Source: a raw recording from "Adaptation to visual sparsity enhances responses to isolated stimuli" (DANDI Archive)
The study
The authors image genetically targeted neurons of the motion-vision pathways in the optic lobe of living, head-fixed Drosophila viewing light and dark patterns, and ask whether and how responses in the ON (brightening) and OFF (darkening) pathways depend on stimulus sparsity, that is, whether contrast changes are rare and isolated or dense.

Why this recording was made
It is one of many, covering several cell types; nobody chose it for what it shows, and it may be uneventful. Here a subset of direction-selective T4/T5 neurons (SPARC labelling; R59E08 SPARC-I-GCaMP6f, R42F06, nSyb-PhiC31) in a 2-7-day-old female expresses GCaMP6f (brighter = more calcium). Single optic-lobe plane. Top: background-subtracted fluorescence, fixed contrast. Bottom: change from each pixel's clip median (grey none, white brighter, black dimmer), smoothed more. First minute (0-59.69 s) of a 17 min recording; 195 frames, each averaging 4 raw frames, about 0.31 s apart at the stated 13 frames/s (the file also carries a conflicting rate of 3). Stimulus identity and times are not recorded; scale unknown; orientation may be rotated or mirrored. Speckle is photon noise; paired black and white edges may be tissue motion; faint stripes may be stray stimulus light. Bleaching was not corrected.

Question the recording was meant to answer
Does calcium in the labelled T4/T5 neurons change during visual stimulation, and if so where, when and in which direction?

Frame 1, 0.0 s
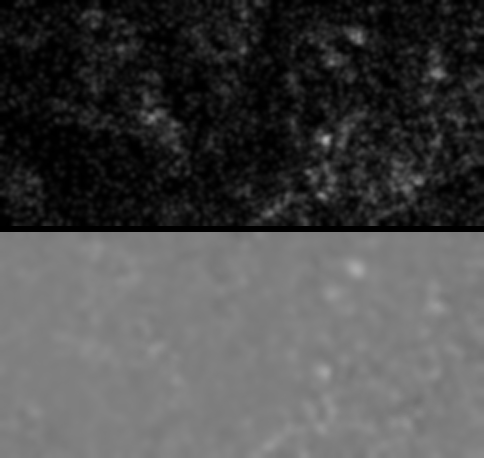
T4 and T5 neurons are the fly's first strongly direction-selective visual cells. T4 dendrites in the medulla compare brightening signals from neighbouring columns, and T5 dendrites in the lobula do the same for darkening. Both send axons to the lobula plate, where terminals sort into four layers by preferred direction. Depolarisation opens voltage-gated calcium channels, so GCaMP6f should brighten in a neurite when motion or a local contrast change drives it. The experiment asks whether such responses depend on how sparse those changes are.

SPARC labels only a random subset of the cells, which fits the scattered signal here: a few compact puncta, probably dendritic tufts or axon terminals, lie among faint, patchy neurites, with a denser side and a dimmer, sparser one. One frame cannot separate T4 from T5 or assign a neuropil.

Resting calcium appears low in most of the labelled arbor, as GCaMP6f is dim almost everywhere. Several puncta on the denser side, and a thin neurite-like streak near them, are modestly above their own median for the minute. Their calcium may be raised as the recording opens, but unbleached indicator or a slight shift of tissue could also contribute, and no stimulus can be tied to it.

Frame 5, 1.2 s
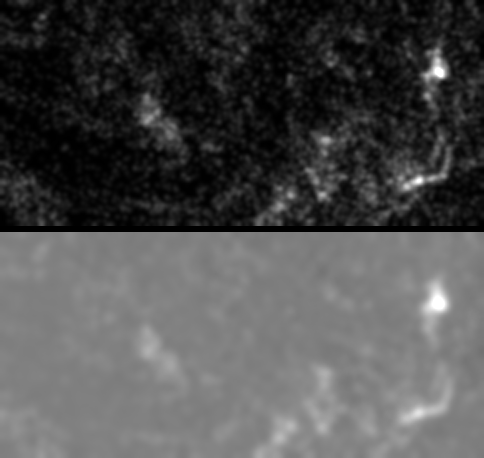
A small subset of the labelled T4/T5 arbor has taken on a large calcium load while most of it stays near rest. A compact, branched tuft at the outer edge of the denser side brightens abruptly between 0.3 and 0.6 s and stays high through 1.2 s. It keeps its place with no matching dark edge, which favours calcium entry over tissue movement, probably through voltage-gated channels opened by synaptic drive.

A thin, hooked neurite below it is faint at 0.6 s and clearly bright only at 1.2 s. It could belong to the same cell, its calcium rising later or more slowly, or to a neighbour driven later; its changing outline means a focal shift may contribute. A patch on the sparser side rises more modestly from 0.6 s. Such selectivity fits local visual drive, but no stimulus timing confirms it.

The upper puncta raised at 0 s had faded by 0.3 s, too fast for bleaching to be a likely explanation.

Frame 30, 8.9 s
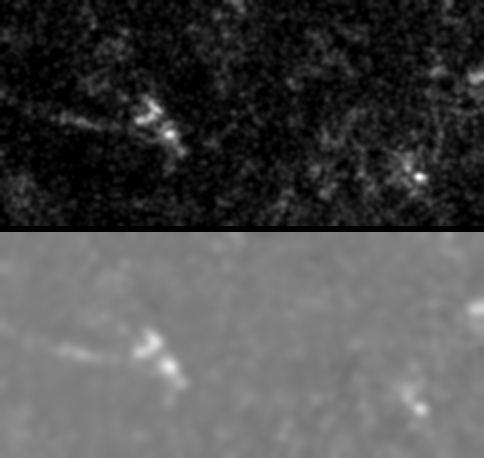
The labelled T4/T5 neurites are active in turns, with calcium rising in one small group and clearing before or while another rises. The outer tuft holds its load to 3.4 s, with a second peak at 3.1 s, then falls to near rest by about 4.3 s. A plateau that ends this abruptly suggests sustained or repeated input rather than slow clearance. The tuft flares again at 7.7 to 8.0 s with the same outline, so the same arbor was probably driven anew, and it is near rest by 8.6 s. A separate spot farther outward, at the edge of the plane, first rises at 8.0 s and is bright at 8.9 s, probably part of a neighbouring cell.

Below the tuft, a second neurite brightens at 2.5 s, fades, and returns at 6.5 s alongside a roughly parallel one while the tuft is nearly quiet. This suggests separately driven cells. By 8.9 s only a punctum stays bright there.

The patch on the sparser side is near rest from 3.7 to 7.7 s, rises at 8.3 s and is bright at 8.9 s together with a thin process leading away from it, probably one cell's arbor and its connecting neurite depolarised together. Dim landmarks hold position, which argues against gross movement, though small focal shifts could alter outlines. Local stimuli crossing different receptive fields would produce such turns, but spontaneous activity remains possible.

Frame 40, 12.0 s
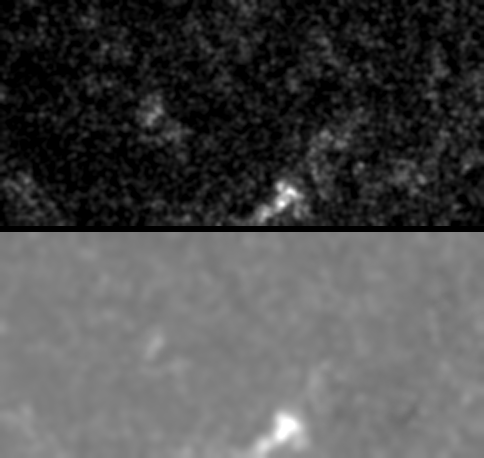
A further labelled arbor joins the sequence. Between the two sides, a branched arbor close to rest at 11.7 s carries one of the strongest calcium loads in the plane by 12.0 s. A rise within about 0.3 s, with no matching dark edge, suggests channel-mediated calcium entry rather than drift, though a focal shift could add to it.

The patch on the sparser side and its thin process fade together to rest by 10.5 s, rise again at 11.1 s, peak at 11.4 s and largely clear by 12.0 s. Repeating the same outline strengthens the one-cell reading, and the brief second transient suggests short synaptic drive rather than sustained depolarisation. A fainter neighbouring patch rises with it, perhaps from a cell sharing its input.

The spot at the plane's edge peaks at 10.5 s and is near rest by 12.0 s. It lies clear of the tuft, which stays quiet, so it probably belongs to a different cell. The punctum below fades too.

Photon noise in unlabelled tissue climbs from 7.7 to 11.4 s, probably because a brightening screen sends more light to the detector. These cells could be answering that change, but the file does not record it.

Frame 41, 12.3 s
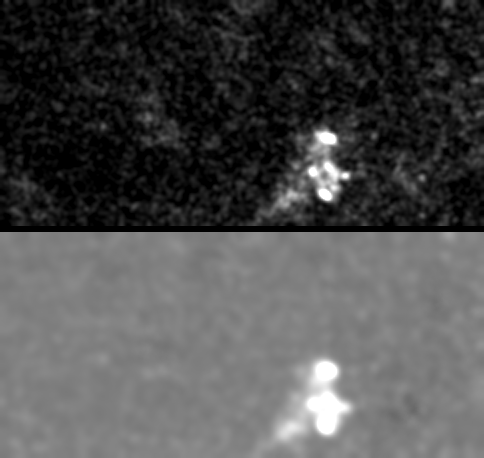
Calcium has jumped to the neighbouring labelled neurites, on the denser side of the arbor that was active at 12.0 s. Within about 0.3 s, a cluster of puncta there goes from faint to the strongest signal so far. One punctum stands apart, and several others ring a dimmer core, with weaker signal bridging the two groups. This beaded pattern probably reflects calcium concentrated in varicosities or terminal boutons, where channels are dense and volumes small, though compact dendritic tips could look similar. The near-simultaneous rise suggests one depolarised cell or a few cells sharing input.

Meanwhile the earlier arbor loses much of its signal but keeps a faint outline, as expected if its calcium entry was brief and calcium is now being cleared. Faint neurites already marked the cluster's position and no dark edge appears, so gross displacement is unlikely, though a focal shift could exaggerate both changes. A stimulus crossing adjacent receptive fields could drive this sequence, but one handover cannot establish motion.

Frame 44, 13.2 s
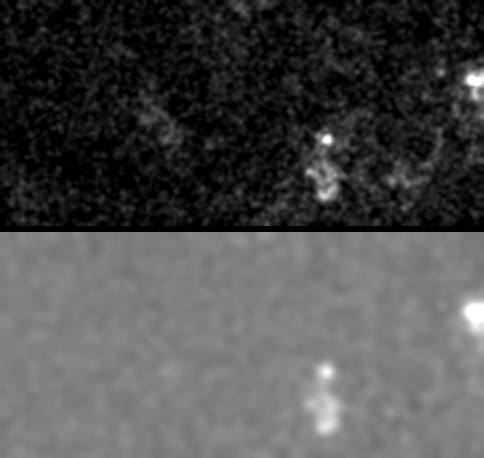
The beaded cluster is clearing its calcium while another labelled arbor takes up a load. The cluster stays strong through 12.6 s, then fades in place, with roughly half to two thirds of its load left by 13.2 s. Calcium entry probably stopped soon after 12.6 s, leaving clearance and GCaMP6f unbinding to set the decline. The separate punctum and the ringed group fade together, joined by a continuous bridge, which strengthens the one-cell reading. The punctum remains brightest, perhaps because it started with more calcium or clears it more slowly. The arbor active at 12.0 s is back near rest.

At the edge of the plane, a compact arbor is faintly raised at 12.9 s and strong by 13.2 s, with a short process below. It occupies the site of the spot that peaked at 10.5 s, so it is probably the same cell driven harder; the tuft nearby stays at rest. The faint neurites between it and the cluster barely change. Activity has now appeared at three sites in outward order, as a moving stimulus could produce, but independent local drive or spontaneous activity would also fit.

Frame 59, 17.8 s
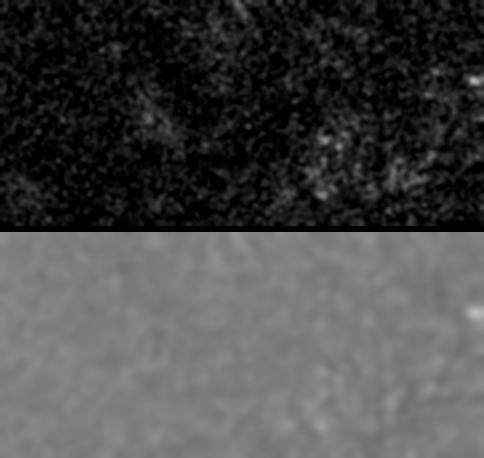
The beaded cell is driven a second time, then the labelled arbor falls back towards rest. Its cluster is dim at 14.2 s but strong again by 14.8 s, with bright puncta joined by a thin stalk. That stalk between the separate punctum and the lower group strengthens the one-cell reading; it probably links boutons or dendritic tips. The cluster is displaced slightly around 14.2 s, with dark patches nearby, so movement or defocus may deepen the dip. With the cluster back in place at 14.8 s, however, the punctum exceeds its 13.2 s level and the ringed group regains its own, which favours fresh calcium entry. The signal then declines through 15.4 s to near rest by 17.2 s, probably as entry stops and calcium is pumped out.

The arbor at the plane's edge loses most of its load by 14.5 s, rises modestly again from 15.1 to 16.3 s, and keeps one small raised spot at 17.8 s. Because the cluster reactivates after this arbor, a single outward sweep no longer explains the sequence; repeated local stimuli or spontaneous activity could.

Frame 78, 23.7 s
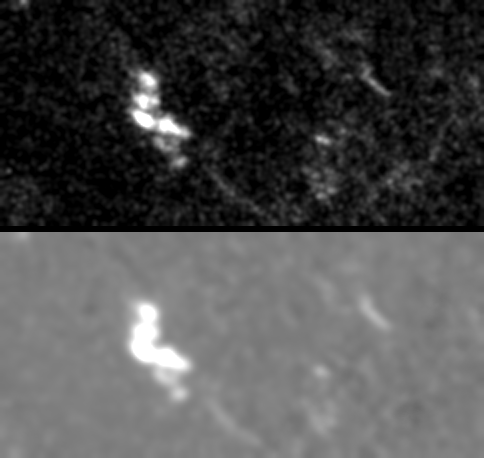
A labelled arbor on the sparser side takes on one of the strongest calcium loads so far, after several quiet seconds in most of the plane. This area is faint through 22.8 s, slightly raised at 23.4 s and intense by 23.7 s, with no matching dark edge, so rapid calcium entry is more likely than displacement. Its swellings are brightest, probably varicosities or dendritic branches, and weaker signal marks a thin process leading toward the denser side. The arbor overlaps the patch active at 8.9 and 11.4 s, but its swellings are arranged differently and the long neurite that brightened with that patch stays dark. A second, overlapping cell is therefore more likely, though other branches of the first could fit.

Before it, the beaded cell has a third, weaker transient: its punctum and lower group rise by 21.2 s, its stalk shows at 22.8 s, and it is fading by 23.7 s. The spot at the plane's edge stays raised through 20.9 s, then clears.

A separate thin neurite on the denser side brightens from 23.4 s. Photon noise in unlabelled tissue stays high to about 21 s and then falls, probably because the screen is darkening. The onsets come with that change, which makes shared visual drive plausible but not proven.

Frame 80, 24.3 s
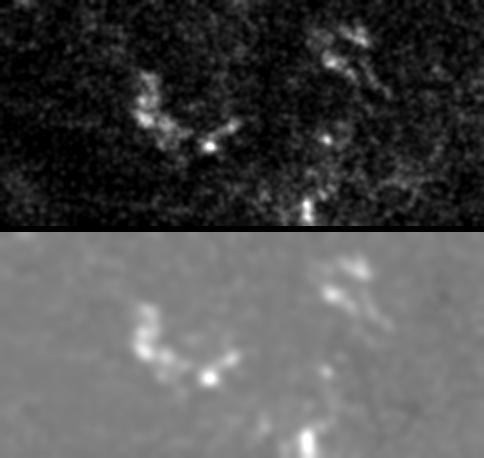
Calcium entry into the sparser-side arbor has probably stopped, while several other labelled neurites take up calcium almost together. The arbor loses much of its signal by 24.0 s and fades further to 24.3 s, with a time constant of about 0.6 s, as expected for a brief drive followed by clearance. Its thin process disappears by 24.0 s and its bead pattern changes, so a small focal shift may exaggerate the first drop.

Next to it, toward the denser side, a punctum and short oblique neurite appear by 24.0 s and strengthen by 24.3 s. They gain calcium as the arbor loses it and lie well apart from the arbor active at 12.0 s, so they probably belong to another cell. Two patches also brighten beside the thin neurite seen at 23.7 s: one peaks at 24.0 s, while the other is still rising at 24.3 s. Below the beaded cell, a compact spot becomes strong only at 24.3 s.

These staggered time courses favour separate local inputs over a uniform focal change. The near coincidence could reflect a broader stimulus or coordinated spontaneous activity.

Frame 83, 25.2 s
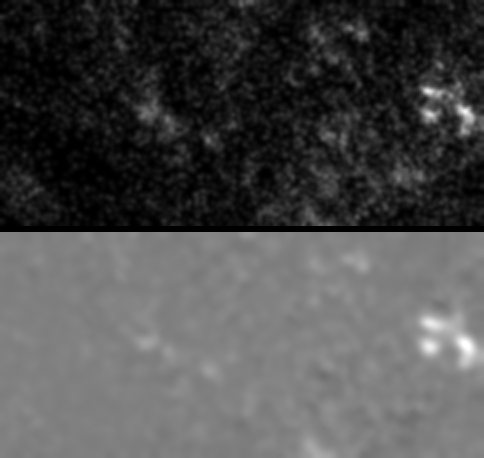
The calcium loads built up across several arbors by 24.3 s are being cleared, and then a new one enters at the denser side's outer edge. The sparser-side arbor, the neighbouring punctum with its oblique neurite and the compact spot below the beaded cell all dim by 24.6 s and are weak by 24.9 s. Calcium entry had probably stopped in each, leaving extrusion and GCaMP6f unbinding to set the decline. The two patches beside the thin neurite hold modest signal through 24.9 s and fade by 25.2 s, so their input may have lasted longer.

The outer-edge arbor shows little signal at 24.9 s but is intense by 25.2 s, with three bright swellings, two joined by a weaker bridge. It lies just below the tuft active in the first seconds, which is still at rest, so a neighbouring cell was probably driven; since one swelling sits where the tuft's small lower outgrowth lay, separate branches of one cell remain possible. The onset suggests rapid channel-mediated entry. A faint dark patch beside it and slightly altered outlines elsewhere allow for a small movement, but that hardly explains so large a rise. Decay before this onset again favours local, sequential drive; its source remains unknown.

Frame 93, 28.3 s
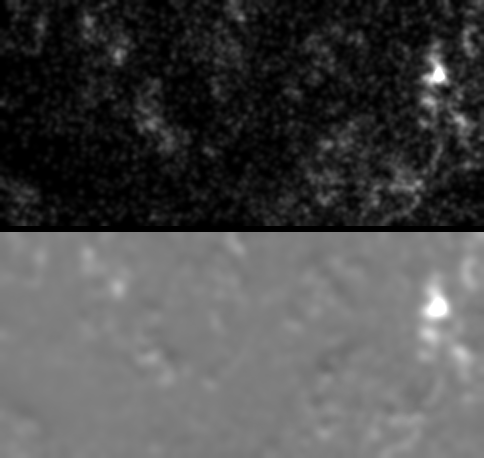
Calcium at the outer edge moves from the arbor loaded at 25.2 s to the tuft above it. The arbor peaks at 25.5 s. Its outer swelling becomes part of a stout branch, strong to 26.2 s and much weaker by 28.3 s. The two smaller swellings lose much of their signal by 26.2 s but keep a modest, uneven load. Meanwhile a punctum just above them, at rest at 25.2 s, becomes intense by 26.8 s, dips slightly at 27.4 s and is strong from 27.7 to 28.3 s. By then it has the position and outline of the tuft active in the first seconds, so it is probably that arbor driven again.

Opposite trends this close together suggest either a second labelled cell driven later, or one cell whose branches receive input at different times. The long duration points to sustained or repeated input, since GCaMP6f alone would decay sooner. The small dip could separate two bouts of entry, but slight tissue movement or defocus could also cause it.

A thin process curving away below the arbor becomes visible from 26.8 s. It may be a connecting neurite with a little calcium, or one brought into focus. Elsewhere activity stays low, apart from weak spots on the sparser side at 28.3 s.

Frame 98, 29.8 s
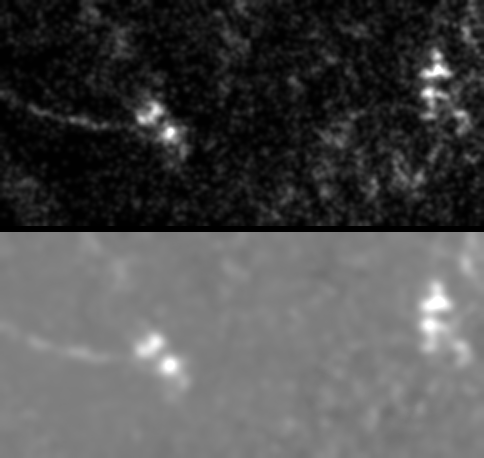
Labelled arbors on opposite sides of the plane take up calcium almost together. The sparser-side patch is near rest at 29.2 s, modestly raised by 29.5 s and strong by 29.8 s, concentrated in two neighbouring swellings. A long thin neurite leading from it, away from the denser side, brightens over the same steps. It is probably this cell's connecting neurite or axon; such parallel timing suggests depolarisation opening calcium channels along it, rather than calcium diffusing slowly out of the arbor. The swellings and neurite repeat the outline seen at 8.9 and 11.4 s, so this is probably that cell, not the differently shaped arbor active at 23.7 s.

At the outer edge, the tuft holds its load to 28.6 s, loses about half by 29.2 s and is fully loaded again at 29.8 s. The short crosswise branches below it, moderately loaded at 29.2 and 29.5 s, strengthen with it, probably through renewed drive. Outlines blur at 28.6 to 28.9 s, when the curved process below gives way to a different oblique one that then disappears. This favours a brief focal shift, which could also have deepened the dip. Shared stimulation could explain the coincidence, but so could chance.

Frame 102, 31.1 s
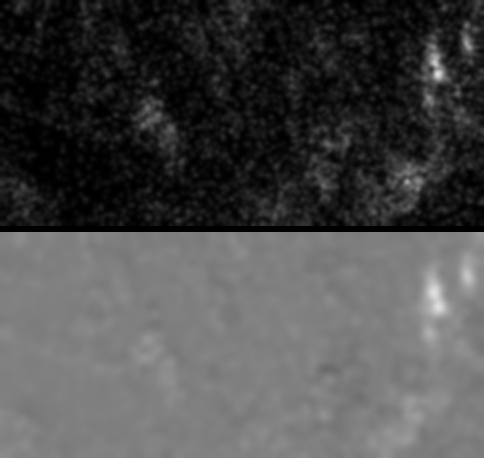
The sparser-side cell is clearing its calcium load, while activity at the outer edge narrows to the tuft. The two swellings dim by 30.2 s, hold at a moderate level to 30.5 s and approach rest by 31.1 s. Their long neurite fades over the same period, supporting the view that both belong to one briefly depolarised cell. The pause in decline may mean a little calcium was still entering.

At the outer edge, the lower crosswise branches lose about half or more of their signal within 0.3 s, by 30.2 s, but the tuft above them stays intense through 30.8 s before weakening. It again has the outline it showed in the first seconds. Continued local input could sustain it, or the branches could belong to different cells. The lower loss is fast for GCaMP6f decay, so a focal shift probably contributes. Shifting outlines of the curved process below, and smeared ones at 31.1 s, point the same way, making its patchy brightening weak evidence for calcium entry. A short neurite farther outward remains modestly raised, perhaps receiving separate input.

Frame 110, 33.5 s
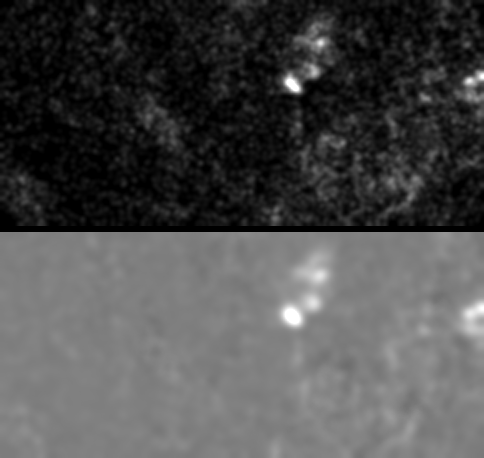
Calcium drive leaves the outer tuft and appears in two other labelled arbors almost together. The tuft and the branches below it stay loaded through 32.3 s. The tuft is still strong at 32.6 s, with a small rise suggesting renewed input, but it is near rest by 33.2 s. Such a loss is fast enough that defocus may add to clearance.

By 33.2 s a branched arbor at the denser side's inner margin carries a strong load. It lies near the two patches active at 24.3 s but has a different shape, and it is far from the arbor active at 12.0 s. By 33.5 s a punctum next to its branches, barely raised before, becomes the strongest signal in the plane. This could be one cell with unequal branch drive, or two cells driven in turn. The arbor at the plane's edge that was active at 13.2 s rises alongside. The sparser-side patch stays in place, so gross displacement cannot explain these onsets.

The thin process below the tuft peaks at 32.6 s and fades by 33.5 s. That peak makes some calcium entry more likely, although its changing outline still points to focal shifts.

Photon noise in unlabelled tissue, low since about 26 s, begins to climb at 32.6 s, probably as the screen brightens again, so a shared visual cause is plausible.

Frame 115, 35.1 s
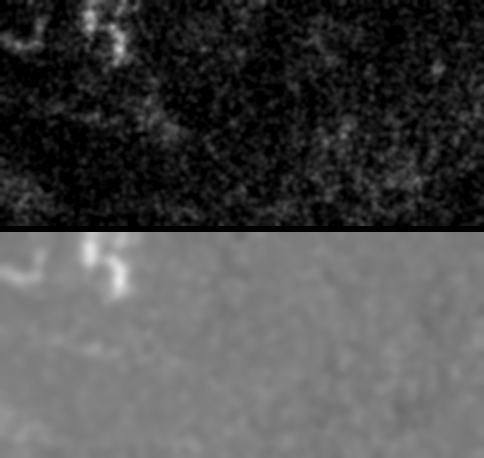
Calcium activity leaves the denser side and appears on the sparser side, in labelled neurites that had been near rest. The punctum and its neighbouring branches dim sharply by 33.8 s and are almost at rest by 34.5 s, while the outermost arbor clears more gradually. Entry has probably stopped in each, leaving extrusion and indicator unbinding. A thin process running down from the punctum shows best at 33.8 s, perhaps its connecting neurite carrying a smaller load.

A separate bent neurite between the two sides is faint at 34.2 s, clear at 34.5 s and gone by 35.1 s. Two beaded branches on the sparser side then rise within about 0.3 s at 34.8 s and strengthen by 35.1 s, when a hooked neurite beyond them joins. They could belong to one depolarised cell or to neighbours driven in turn.

The resting patch below them holds position, which argues against gross movement. The branches' changing shape and blurred denser-side neurites still allow for a focal shift.

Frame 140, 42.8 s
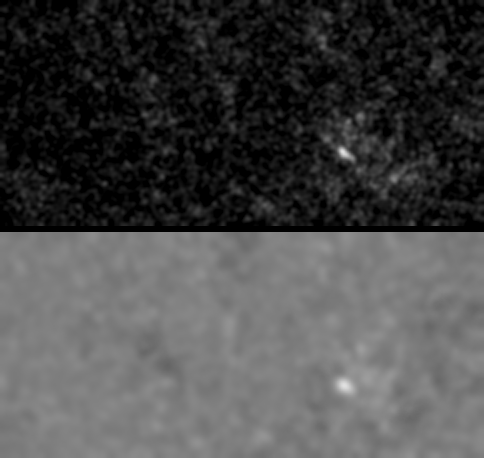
The labelled T4/T5 neurites spend several seconds near rest, then calcium rises in one small compartment on the denser side. The two beaded branches and hooked neurite on the sparser side have cleared by 36.3 s, so their drive was brief. No strong load appears anywhere between 36.3 and 42.5 s, when the denser-side neurites show only their faint baseline. Photon noise in unlabelled tissue reaches its upper plateau by about 37.5 s and stays there, as it did during the lull between 16 and 21 s. If that noise tracks screen light, these cells are quiet while the light level is high and steady, as neurons that prefer moving contrast edges would be. A stimulus outside their receptive fields or a gap in spontaneous activity would also fit.

A compact spot flickers weakly at 41.5 s, is unremarkable at 42.5 s and is intense by 42.8 s, as a short oblique segment with only weak signal around it. A rise this sudden favours local calcium entry, probably in a bouton or dendritic tip, over a general rise through an arbor. The sparser-side resting patch is slightly below its median at 42.8 s, so a focal shift may contribute.

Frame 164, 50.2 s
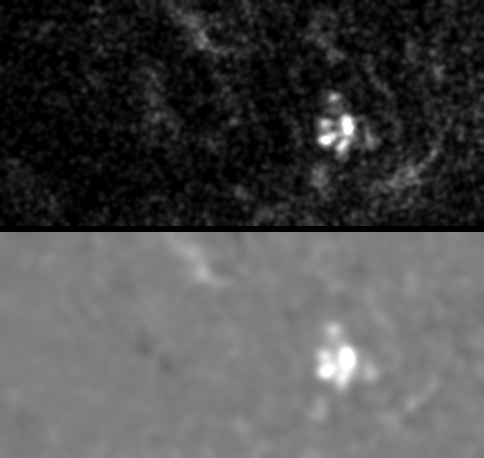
Several labelled arbors take up calcium in turn, ending with two large loads. The compact spot is still strong at 43.1 s and has lost most of its signal by 44.0 s. As it fades, a pair of patches at the denser side's margin brightens at 43.4 to 43.7 s in the arrangement seen at 24.3 s, so probably the same arbor is driven again. The area around the compact spot flares briefly at 45.5 s, and little stands out at 46.5 s.

By 47.7 s an arbor between the two sides, cut off by the edge of the plane, is intensely loaded along a stout process and its side branches, one ending in a bouton-like swelling. The load peaks at 48.0 s. Such continuous filling suggests one cell strongly depolarised. The side branches are nearly clear by 48.9 s, while the stem keeps a fading signal to 50.2 s, probably because thicker processes extrude calcium more slowly or started with more. The tissue shifts slightly at 47.7 to 48.9 s, but the arbor dims through that period, favouring a real transient.

By 50.2 s a denser-side cluster is intense, its puncta ringing a dimmer core with one set apart. It resembles the beaded cell but lies clearly to one side of that cell's ring, by far more than the tissue moved, so it is probably a neighbour with a similar arbor. These two large loads come as photon noise falls from 46.5 to 50.8 s, probably because the screen is darkening.

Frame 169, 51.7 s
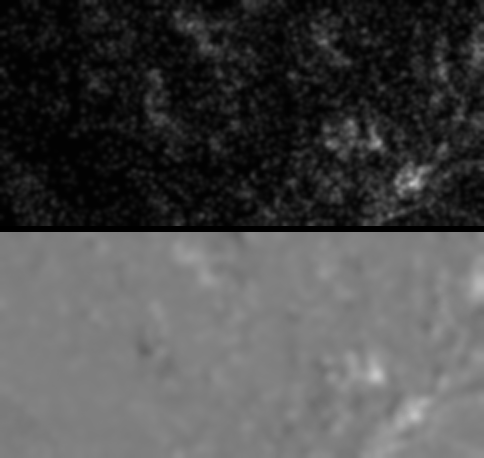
The cluster loaded at 50.2 s is clearing its calcium while a swelling just outward of it is loaded later. The cluster's brightest puncta lose much of their signal by 50.5 s, then fade more gradually to a faint ring by 51.7 s. The overall time constant of about 0.8 s is what one would expect if entry has stopped and extrusion and GCaMP6f unbinding set the decline. Its outlines blur at 50.5 s, so a focal shift may exaggerate the first drop.

The outward swelling, weak at 50.2 s, strengthens at 50.8 s, holds steady through 51.4 s and is partly cleared by 51.7 s. Its opposite trend favours a separate local input, to a neighbouring cell or a later-driven branch.

Farther outward, a compact arbor is modestly raised by 51.7 s beside thin processes, and a patch at the plane's edge is raised from 51.4 s. The processes change course between moments, so tissue movement or defocus makes these weaker evidence for calcium entry. The order is outward, but with no recorded stimulus it cannot be read as a response to motion.

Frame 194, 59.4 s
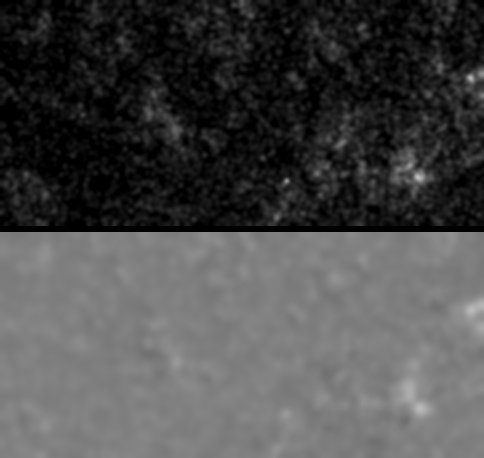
The labelled T4/T5 neurites near the end of the minute show brief, local calcium loads. The cluster's ring is at its faint baseline soon after 51.7 s, and the swelling just outward clears by 52.6 s.

The outer tuft flickers weakly around 55.4 s, is back at rest at 56.3 s, then rises abruptly between 56.6 and 57.2 s and is strong until about 58.2 s. It is near rest by 58.8 s. The sudden onset suggests rapid channel-mediated entry, and the outline and position repeat the tuft's earlier loads, allowing for a small displacement of the tissue.

Below it, one thin neurite becomes strong at 55.7 s and a parallel one by 56.9 s; both have faded by 58.2 s apart from one outer segment. The sparser-side resting patch is below its median through 56.9 s and recovers by 58.2 s, when its long neurite also shows faintly, so a focal shift probably helped expose these neurites. Their staggered brightening during that shift still favours some calcium entry.

At 59.4 s the compact arbor beside these neurites keeps a modest load, and a spot at the plane's edge is rising, perhaps driven separately. Photon noise in unlabelled tissue, low since about 51 s, turns up again at 58.2 s, probably as the screen brightens.

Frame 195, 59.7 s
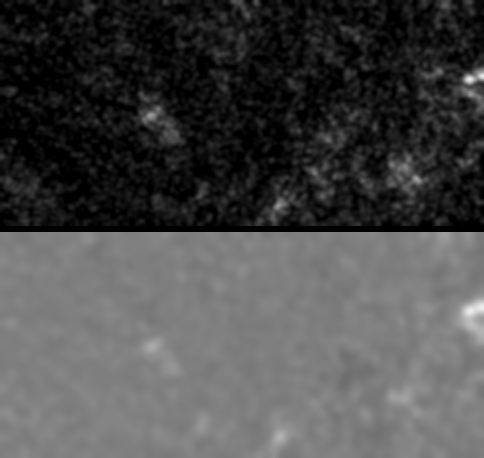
The last interval shows the same local pattern, with calcium rising in one labelled arbor as it falls in another. The spot at the plane's edge, raised at 59.4 s, is now intense. It resolves into two neighbouring swellings with a weaker branch hooking below them, cut off by the edge of the plane. Filling of swellings and branch together suggests one depolarised cell whose calcium is still rising, and makes real entry more likely than a shift alone. Its site matches the arbor active at 10.5, 13.2 and 33.5 s, so the same cell is probably driven again.

The compact arbor on the denser side meanwhile loses much of its modest load, most clearly at its brightest punctum. The sparser-side patch rises slightly, but toward its other end, and a small spot between the two sides also strengthens. A focal shift could explain part of these weaker changes.

Across the minute, calcium changes are mainly brief, local increases in different arbors, followed by a return toward rest. The edge arbor has become active soon after each of the three rises in photon noise, which probably mark a brightening screen, and the plane was quietest when that noise was high and steady. This favours visual drive for part of the activity, but without recorded stimuli neither that nor direction selectivity is established.

